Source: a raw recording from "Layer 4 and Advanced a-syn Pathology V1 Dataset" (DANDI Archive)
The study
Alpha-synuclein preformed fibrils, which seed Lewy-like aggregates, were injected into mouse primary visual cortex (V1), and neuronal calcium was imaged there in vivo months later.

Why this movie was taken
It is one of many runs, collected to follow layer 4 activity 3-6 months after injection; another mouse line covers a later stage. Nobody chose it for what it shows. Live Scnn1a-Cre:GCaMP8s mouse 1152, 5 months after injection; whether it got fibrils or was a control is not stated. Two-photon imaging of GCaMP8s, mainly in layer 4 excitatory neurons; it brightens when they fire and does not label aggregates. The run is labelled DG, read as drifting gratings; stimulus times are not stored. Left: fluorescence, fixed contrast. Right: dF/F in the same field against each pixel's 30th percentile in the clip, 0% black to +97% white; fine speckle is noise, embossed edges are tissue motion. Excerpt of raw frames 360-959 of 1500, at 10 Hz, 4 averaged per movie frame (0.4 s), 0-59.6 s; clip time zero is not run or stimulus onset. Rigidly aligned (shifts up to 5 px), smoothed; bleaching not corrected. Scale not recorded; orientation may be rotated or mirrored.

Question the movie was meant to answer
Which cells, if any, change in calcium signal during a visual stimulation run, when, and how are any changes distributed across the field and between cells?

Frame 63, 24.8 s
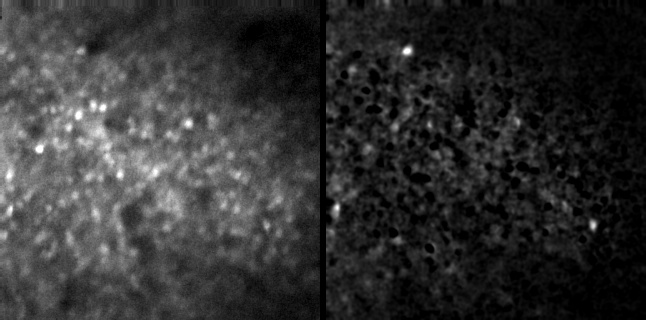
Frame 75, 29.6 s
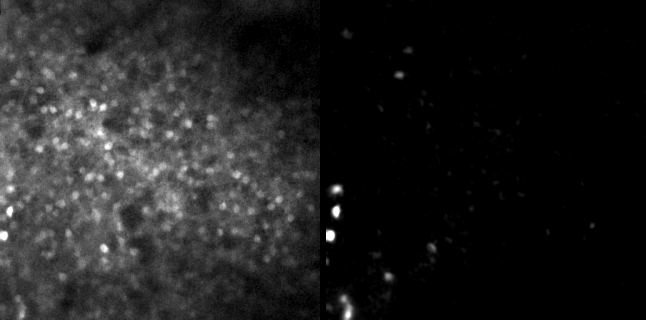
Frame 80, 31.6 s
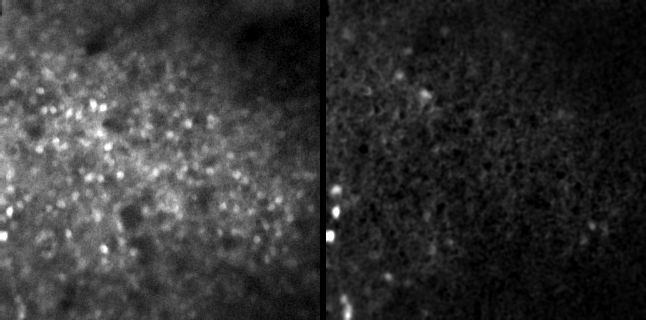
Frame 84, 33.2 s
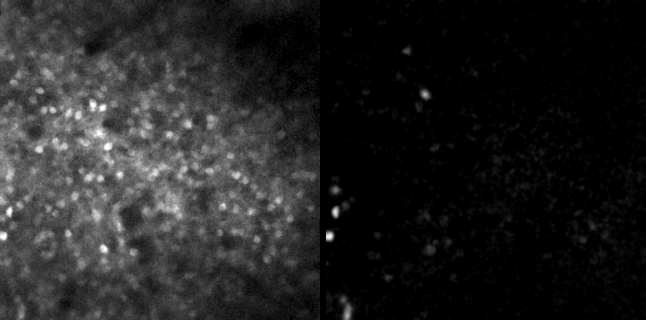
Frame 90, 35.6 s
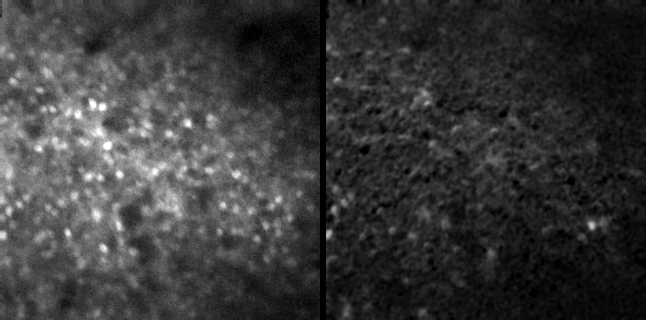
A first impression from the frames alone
A micro-cluster goes from inconspicuous to the dF/F ceiling and holds there for about 8 s. Seen: three adjacent cells, barely visible in raw fluorescence before, become some of the brightest in the field by 25.2 s. Two stay at or near ceiling until about 33 s, with the tissue refocused for most of that time. They end unevenly, the upper cell first. A one-step registration shift could bring edge cells into view, but not hold them up for 8 s while other cells keep their positions. Established: GCaMP8s decays in hundreds of milliseconds, so spiking or raised calcium must persist. Inference: sustained drive, local recurrent excitation or poor calcium handling; local hyperexcitability after fibril seeding is possible, but treatment is unknown and long bouts also occur in this mouse's spontaneous run.

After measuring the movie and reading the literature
Seven visual-cortex cells switch on together, four for seconds
In one minute of imaging of mouse visual cortex, seven of 233 measured spots brightened within about half a second of each other, just as the image briefly blurred, and four of them, all at one edge of the view, stayed bright for about eight seconds; what drove them is not known.

The long brightening is real in the pixels; its cause is untested, and a tight three-cell cluster is not what was counted.

What is seen. All three named somata step up at 24.8-25.2 s and stay above half their maximum for 10.0, 9.6 and 8.0 s, the upper one ending first. Seven of 233 regions rise by more than 0.3; one lies about 255 px away and, like another, lasts only 2.4 s. Four of 233, all at the left edge, stay above threshold from frame 65 to 83. The edge excess is 4 of 7 (p=0.005, but chosen after looking), while the compactness of all seven is not significant. An eighth cell joins at 28.8 s.

Artefacts. The image blurs at onset, then sharpens; residual shift is at most 0.4 px, no cell is lost, and the background pattern recovers to 0.95-0.97 against 0.986 before, so a small focus change remains possible. Two ceilings are partly display clipping; an unclipped cell shows the same bout. Averaging four raw frames cannot create a bout of over 20 movie frames, but could hide fast modulation. The excerpt holds one such event.

What drove it? Movement is suggested, not shown. Across five blurs recruitment exceeds shifted times (15 vs 6.8, p=0.023), but responders are 8, 1, 0, 1 and 5; leaving out either large event removes significance (p=0.33, 0.12), and mouse 1844 gives p=0.08-0.17. No running record exists. Gratings may contribute: 5 of 5 grating runs carry a 4 s population rhythm absent from the spontaneous run, and these cells are silent in the 60 s spontaneous clip. The bouts outlast two cycles without a common inner period, a weak test here. Six lasting cells release within 2.8 s, closer than chance (p=0.003-0.009), but they were picked for lasting; with the two brief cells included there is no grouping (p=0.50).

How unusual? Bouts of 6 s or more number 17 here, 38 in this mouse's spontaneous run, 12 in its second grating run, 22 in mouse 1085, 1 and 0 in two others. The spontaneous run also has local synchronous groups (p=0.013).

Nearest opened work, PMC5030095, shows layer 4 excitatory cells in normal V1 changing with locomotion under gratings; what remains is one longer co-active bout of unknown cause. PMC8643497 reports unchanged transient kinetics after seeding. Treatment of this mouse is unknown, so nothing here bears on alpha-synuclein. The record does not mention the event, and no source paper was found. Unclipped 10 Hz traces, stimulus times, running data and the injection key would decide.

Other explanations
(a) Grating-driven response of similarly tuned cells, about 0.25 (may coexist with state). For: 5 of 5 grating runs have a population rhythm of best period 3.90-4.05 s, missing from the spontaneous run; A-F are silent in that run; B and C recur after 23.6 s. Against: the 8-10 s bouts outlast two cycles and in-plateau best periods scatter from 2.7 to 6.9 s. That test is weak: clipping in A and B, 20 frames, and main has the weakest rhythm (P(4.0)/mean 2.3-3.5).
(b) Local cluster with recurrent excitation or fibril-related hyperexcitability, about 0.1. For: left-edge excess 4 of 7 (p=0.005, post hoc); all four cells above threshold throughout frames 65-83 are at that edge; the 48.4 s set is more compact by pair distance (p=0.009); edge cropping hides members. Against: G joins at once, E late, whole-set compactness not significant. Treatment unknown, so the fibril part is untested.
(c) Poor calcium clearance, about 0.02. For: A keeps 0.4-0.5 until about 45 s. Against: B and C fall and re-rise.
(d) Focus change, about 0.05. For: blur at onset, incomplete pattern recovery, no z-stack. Against: 0 of 233 cells lost, flanking cells keep position, E starts later.

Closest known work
Nearest: PMC5030095 (opened in passages). Layer 4 excitatory cells of mouse V1 respond to locomotion much as layer 2/3 does; in darkness excitatory cells are largely non-responsive. Same: layer, area, gratings, single-cell activity changes. Differs: running measured, normal mice. Left as new: only one 8-10 s co-active bout in one mouse, cause unknown.
PMC8643497 (opened): striatal fibrils, S1, GCaMP6s. Larger and more correlated whisking-linked activity, unchanged transient kinetics. Differs: area, known treatment, group statistics, no such bout.
PMC8376248 (opened in passages): spontaneous and evoked ensembles in layer 2/3 of mouse visual cortex, some transient. Differs: layer, stimulus.
PMC11888233 (opened in passages; preprint): strongly locomotion-modulated V1 layer 2/3 cells are spatially clustered. Differs: layer; movement measured.
PMC10060165 (opened in passages): jGCaMP8s is the slow-decay member of a fast family; an 8 s plateau needs continued calcium (inference).

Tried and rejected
Registration jump: residual shift at most 0.4 px. Display clipping as the whole effect: unclipped D shows the same bout. 4-frame averaging cannot make a 20-25 frame bout, but it hides spikes or fast modulation; the excerpt gives one event and a 60 s silent control out of 300 s. The per-pixel clip baseline affects only the right panel; the bout is in left-panel intensity too. Movement trigger as a firm claim: dropped after leave-one-out and mouse 1844. Common release for all followed cells: not supported, p=0.50. Compact cluster over all responders: not significant. Separate 4 s transients in the plateau: no common period, weak test. Stimulus cycle length from population vectors: inconclusive. My earlier half-fall measure searched only from frame 81 and so biased offsets together; replaced in a check. G's value there was 39.2 s, after it fired again. A check failed; part of a check failed and was rerun in a check.

